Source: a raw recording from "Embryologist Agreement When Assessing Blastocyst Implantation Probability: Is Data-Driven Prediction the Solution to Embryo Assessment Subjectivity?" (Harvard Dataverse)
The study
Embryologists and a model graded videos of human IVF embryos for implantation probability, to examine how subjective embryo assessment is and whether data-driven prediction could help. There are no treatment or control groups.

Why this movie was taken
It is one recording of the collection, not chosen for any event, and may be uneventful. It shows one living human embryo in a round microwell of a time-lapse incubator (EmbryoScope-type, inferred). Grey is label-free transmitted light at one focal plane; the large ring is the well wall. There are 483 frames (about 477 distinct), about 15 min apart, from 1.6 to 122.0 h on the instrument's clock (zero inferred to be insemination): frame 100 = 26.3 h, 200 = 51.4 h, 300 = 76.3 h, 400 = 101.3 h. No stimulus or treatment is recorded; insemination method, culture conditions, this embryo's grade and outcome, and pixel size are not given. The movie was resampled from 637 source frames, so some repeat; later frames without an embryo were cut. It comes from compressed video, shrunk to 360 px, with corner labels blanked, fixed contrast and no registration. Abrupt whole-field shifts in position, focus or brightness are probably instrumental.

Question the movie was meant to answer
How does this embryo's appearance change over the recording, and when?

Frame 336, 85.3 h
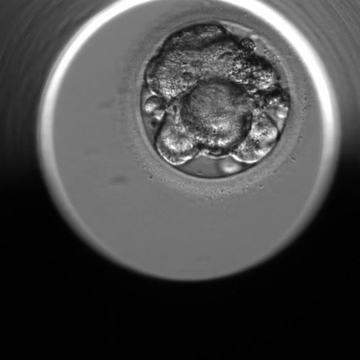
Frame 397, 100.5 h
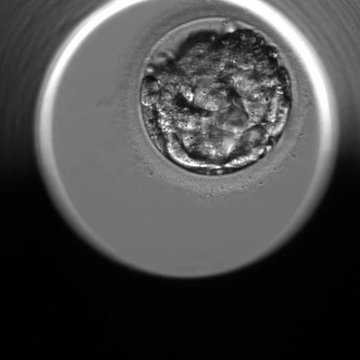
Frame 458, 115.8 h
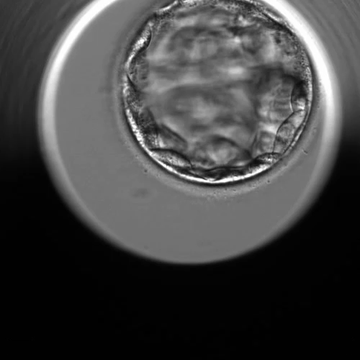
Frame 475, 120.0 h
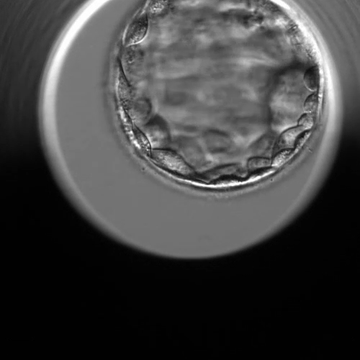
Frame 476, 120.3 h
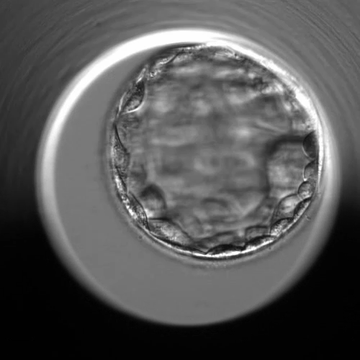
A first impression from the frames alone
The young cavity collapses before it has stretched the zona. Sharp cavity faces are present at 101.3 h, the notes place collapse within one frame by 102.0 h, and cavities are again visible at 104.8 h. Since the zona is still thick and unstretched, elastic recoil of the zona is an unlikely driver. Active cell contraction or an immature junction opening is more likely by inference. That makes this event mechanically distinct from the later contraction.

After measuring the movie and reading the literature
Young embryo cavity empties before the shell stretches
In one 15-minute step at about 102 hours, this human embryo's young fluid cavity emptied and the embryo pulled away from its almost unmoving shell, refilling within about two and a half hours; early collapses like this have already been counted in a large clinical series.

What is not tested comes first: no measurement here separates opened junctions from active contraction, so the cause is inferred. One embryo with an intact zona shows the full event.

The embryo begins to hollow out at about 98-100 h. By frame 402 (101.8 h) it has clear, sharp-faced cavities and nearly fills its shell, the zona. One frame later they are gone. The embryo is a dense ball, still held on the right but withdrawn elsewhere, with clear fluid and fragments in the gap. Hand outlines give a fall of about 25% in area, to about the size of the compact embryo at frame 391. Cavities return in about an hour and the gap closes after about two and a half. The surroundings stay steady in position and focus. Uneven source sampling may hide intermediate stages, but cannot create a gap lasting about ten frames.

The first reader argued that an unstretched zona could not have driven this. That is largely right. The zona shortens by 0.16-0.19% in the cleaner measurement, up to 0.45% in one that may include embryo edge, after lengthening by 0.2-0.4%. So it was lightly loaded rather than slack, and the reader's own refutation test, zona narrowing, is met, but at a scale far too small to explain the embryo's shrinkage. The shift is a fraction of a pixel in compressed video, so its exact size is uncertain.

At the late contraction (479-480) the zona shortens by roughly 3%, with the embryo mostly still against it (fits vary from 2.9 to 6.7%). The movement therefore differs between early and late in this one embryo. A different cause does not follow: a leak could start both, with the stretched zona adding to the second. The simplest account of the early event is a transient leak and ordinary tissue tension (inference).

In the other movies, XIYT_130 collapses fully at about 95 h under a thick zona that has an opening; its zona strain is within noise. RYUT_1198 shrinks partly at about 90 h with no zona change. FFDW_73 shows no full collapse in frames 386-430.

The dataset record does not mention it, and the associated paper was not found. The phenomenon is in print: PMC11247853 counts collapses before the zona thins, first at 106.6 h on average with shrinkage near 24%, and suggests that early permeability-related contraction may be normal. A review also describes cycles of growth and collapse. What is left is a small zona-strain measurement in one embryo.

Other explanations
1. Active contraction of outer cells as the trigger: about 17%. It fits the speed; the size after collapse is 5% below the earlier compact size, which is within error, so it neither shows nor excludes squeezing. It can act with a leak.
2. Elastic recoil of the zona as main driver: under 3%. Zona shortening of 0.16-0.45% is at most about 0.9% in area, against about 25% for the embryo, which also detaches. In RYUT_1198 partial shrinkage came with no measurable zona change (-0.02%). A small contribution here is not excluded.
3. Cell division breaking the seal: a possible trigger within the best explanation; not testable, as divisions cannot be resolved at 402-403.
4. Focus, stage or frame-order artefact: under 2%.
5. Handling or environmental shock: about 3%; no jump in stage or brightness, but no log.

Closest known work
PMC11247853 (passages read): closest. It counts collapses between the start of blastulation and the full blastocyst, defined as the last frame before the zona starts to thin, so exactly this stage. First early collapse at 106.6 +/- 8.2 h, shrinkage 23.9 +/- 4.5%, duration 0.9 +/- 0.9 h; early collapse goes with prolonged blastulation, and embryos collapsing only then had 53.2% euploidy against 50.0% without collapse. It also says early contraction from changed permeability may be normal, and names transient loss of sealing during cell division. Same: stage, time and size (its percentage is defined on cavity area, so only roughly comparable). Differs, and all that is left as new: in the passages read I saw no zona strain at the collapse; recovery here is about 2.5 h.
PMC10546075 (passages read): systematic review; collapse in 37% of blastocysts; gives the Cimadomo definition, counted from the start of blastulation with embryo:zona ratio of 90% or less, which this event meets. Says the mechanism is unclear.
PMC6993169 (passages read): under its rule (volume loss above 50% is collapse) this event would be a 'contraction'.
PMC9860129 (passage read): review stating that the blastocoel is believed to go through cycles of growth and collapse before stabilising.
PMC8096435 (passages read): mouse myosin mutants inflate the lumen at normal rates; the passages do not test collapse.
PMC6993166 (abstract only): contractions and aneuploidy.

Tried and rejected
Automatic embryo segmentation by local texture followed the zona or lost dark regions; replaced by hand outlines. Radial profile shifts mixed drift with strain; replaced by a fit of translation, rotation and dilation. Larger patches (-0.45%) may include embryo edge; smaller ones gave -0.16 to -0.19%, stable to sector removal. Focus and stage jumps rejected. Zona recoil in XIYT_130 could not be told from noise; RYUT_1198 showed none. 'Mechanically distinct' as a claim about cause was dropped: only zona movement differs.
Could processing make it? No averaging or projection is described; frames are single-plane. Resampling 637 frames to even steps means the collapse may be shorter than a step and repeats can hide intermediate frames, but it cannot create the gap, which lasts about ten frames. Compression and shrinking to 360 px could affect sub-pixel zona shifts (about 0.15 px here), so that small value is less secure than the collapse.

